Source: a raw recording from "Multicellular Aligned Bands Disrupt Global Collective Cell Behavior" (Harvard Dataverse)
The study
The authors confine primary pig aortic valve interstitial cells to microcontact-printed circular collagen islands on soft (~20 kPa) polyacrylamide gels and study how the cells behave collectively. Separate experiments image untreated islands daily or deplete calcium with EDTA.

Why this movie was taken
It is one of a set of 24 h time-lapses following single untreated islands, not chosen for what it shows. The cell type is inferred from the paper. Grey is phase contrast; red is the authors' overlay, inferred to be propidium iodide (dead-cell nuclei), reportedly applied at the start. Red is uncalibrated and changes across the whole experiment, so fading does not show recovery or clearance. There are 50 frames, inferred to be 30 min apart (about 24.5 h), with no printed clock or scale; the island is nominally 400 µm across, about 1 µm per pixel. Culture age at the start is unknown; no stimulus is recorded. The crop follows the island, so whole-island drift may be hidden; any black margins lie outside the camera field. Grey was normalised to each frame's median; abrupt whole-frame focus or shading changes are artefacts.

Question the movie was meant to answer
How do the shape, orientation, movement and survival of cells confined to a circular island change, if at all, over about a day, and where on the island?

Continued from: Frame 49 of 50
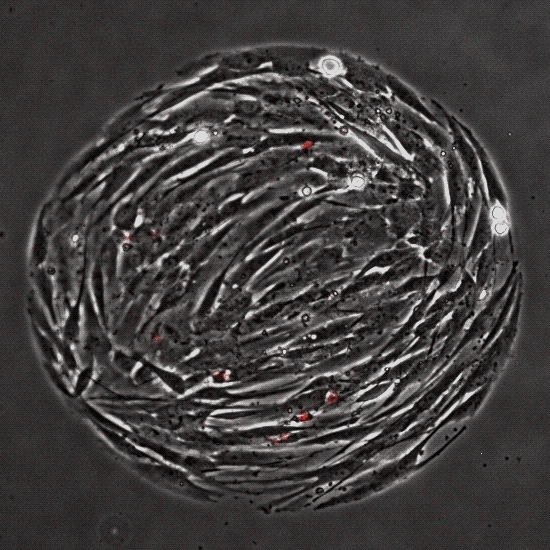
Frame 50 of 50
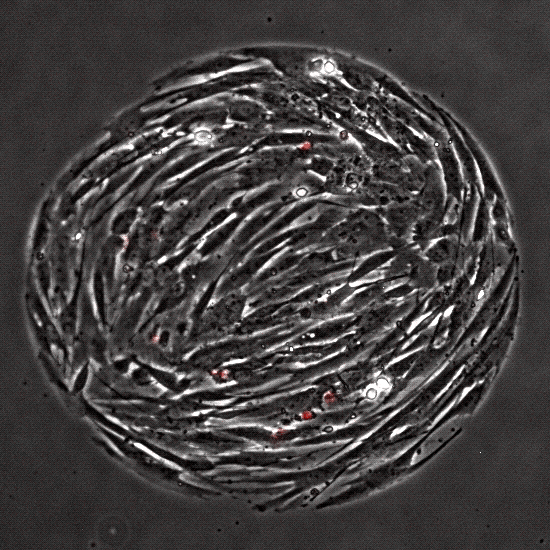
The sheet ends the day still proliferating, and its daughters still fit the local alignment. The right-rim pair loses its rounded form within 30 min and blends into narrow edge cells, as expected if daughters quickly rebuild adhesions. The top-rim ring becomes two unequal bodies side by side along the edge, supporting my expectation of mitosis. In the lower-right interior, a touching pair appears where only spindles lay before, its axis following the bundle, so rounding and probable cleavage fit inside one interval. The upper-left body flattens into a lens, which favours a late-spreading daughter. The upper-interior lobed body shrinks to a dim ring, its fate unclear.

In the right interior, a spindle sharpens beside broad, angular cells, probably as neighbours retract and re-extend. Older dead nuclei shift only about 2–5 µm, so shear is slight here. The round remnant near the top stains a little more strongly, which favours late membrane failure; no spread cell is evidently added. Over the day, division and sliding renewed the sheet and kept its circumferential rim, while the interior went from conflicting bundles to one mostly diagonal array that turns sharply toward the upper right and at the lower left.

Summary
Valve interstitial cells confined to collagen form a crowded contractile sheet. Adhesions, junctions and actomyosin probably hold it together, while the printed edge guides rim cells into circumferential bundles. That rim was present at 0 h and persisted to 24.5 h. Inside it, bundles at conflicting angles gradually took up one shared diagonal: interior order (1 means all parallel) stayed near 0.5 until about 14 h, then rose to about 0.8, and at about 18 h a pair of opposite orientation defects above the centre cancelled. Cells slid past one another: dead nuclei in the lower bundles moved unequally by 3.5 h and reversed direction by 13.5 h. In the fastest stretch, one travelled about 55 µm in the 1.5 h before 20 h. Probable divisions appeared from about 2 h and became frequent from 5.5 h, with dense spells around 7–8 h and 10–12 h, a quieter one near 18 h, and more to the end. Cells rounded, pinched and usually respread within an hour. The upper-right rim opened a notch at 15.5 h, probably because contraction outpulled adhesion, and spindles had largely bridged it by 18.5 h. Seven dead nuclei remained, one probably shedding a fragment; late in the day two small round remnants also stained weakly.

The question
The movie answers most of it. Rim cells stayed long and circumferential, whereas interior cells became more parallel, ending with sharp turns only at the lower left and toward the upper right (frames 1, 28, 50). The rise occurs within the uniformly sharp second half, so focus does not explain it; two other untreated islands showed no comparable rise, so it is not a general rule. Cells changed shape briefly for probable division in both zones (frames 4–7, 9–32, 42–50). Movement was local sliding, best resolved among the lower bundles (frames 8–15, 28, 38–41); whole-island drift is hidden by the crop. Most cells appear to survive, and the only likely late deaths are loosely attached round bodies. Stain vanished at about 10–12 h in this and other islands (frames 21–25), an acquisition effect, so short-lived deaths then could be missed.

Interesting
1. Most clear daughter pairs lay along their bundle or rim, sometimes between retained processes. Mother-cell shape or neighbour tension may orient mitosis, preserving order. Moderately sure; a right-side pair at frame 47, close to an orientation defect, was an exception. Test by labelling chromatin and membranes, measuring division angles against local alignment, and laser-cutting neighbours or tethers.

2. Adjacent lower bundles slid oppositely and reversed, with dead nuclei passing each other. Shifting traction and weak coupling between bundles could explain this. Sure of the unequal motion, less of its cause, since dead nuclei may ride above the sheet. Test by tracking living nuclei with traction microscopy, with and without myosin or cadherin inhibition.

3. The sheet began with about three half-turn defects and one opposing defect, and ended with two, which moved farther apart. Models of spindle cells in a disc relax in the same way as bending in alignment is reduced (PMC8767198). Fairly sure of the change, less of its cause: sliding, division along bundles and the broad, granular cells near the right defect (frames 28, 50) could all contribute. Test by mapping defects across many islands, with division or myosin blocked.

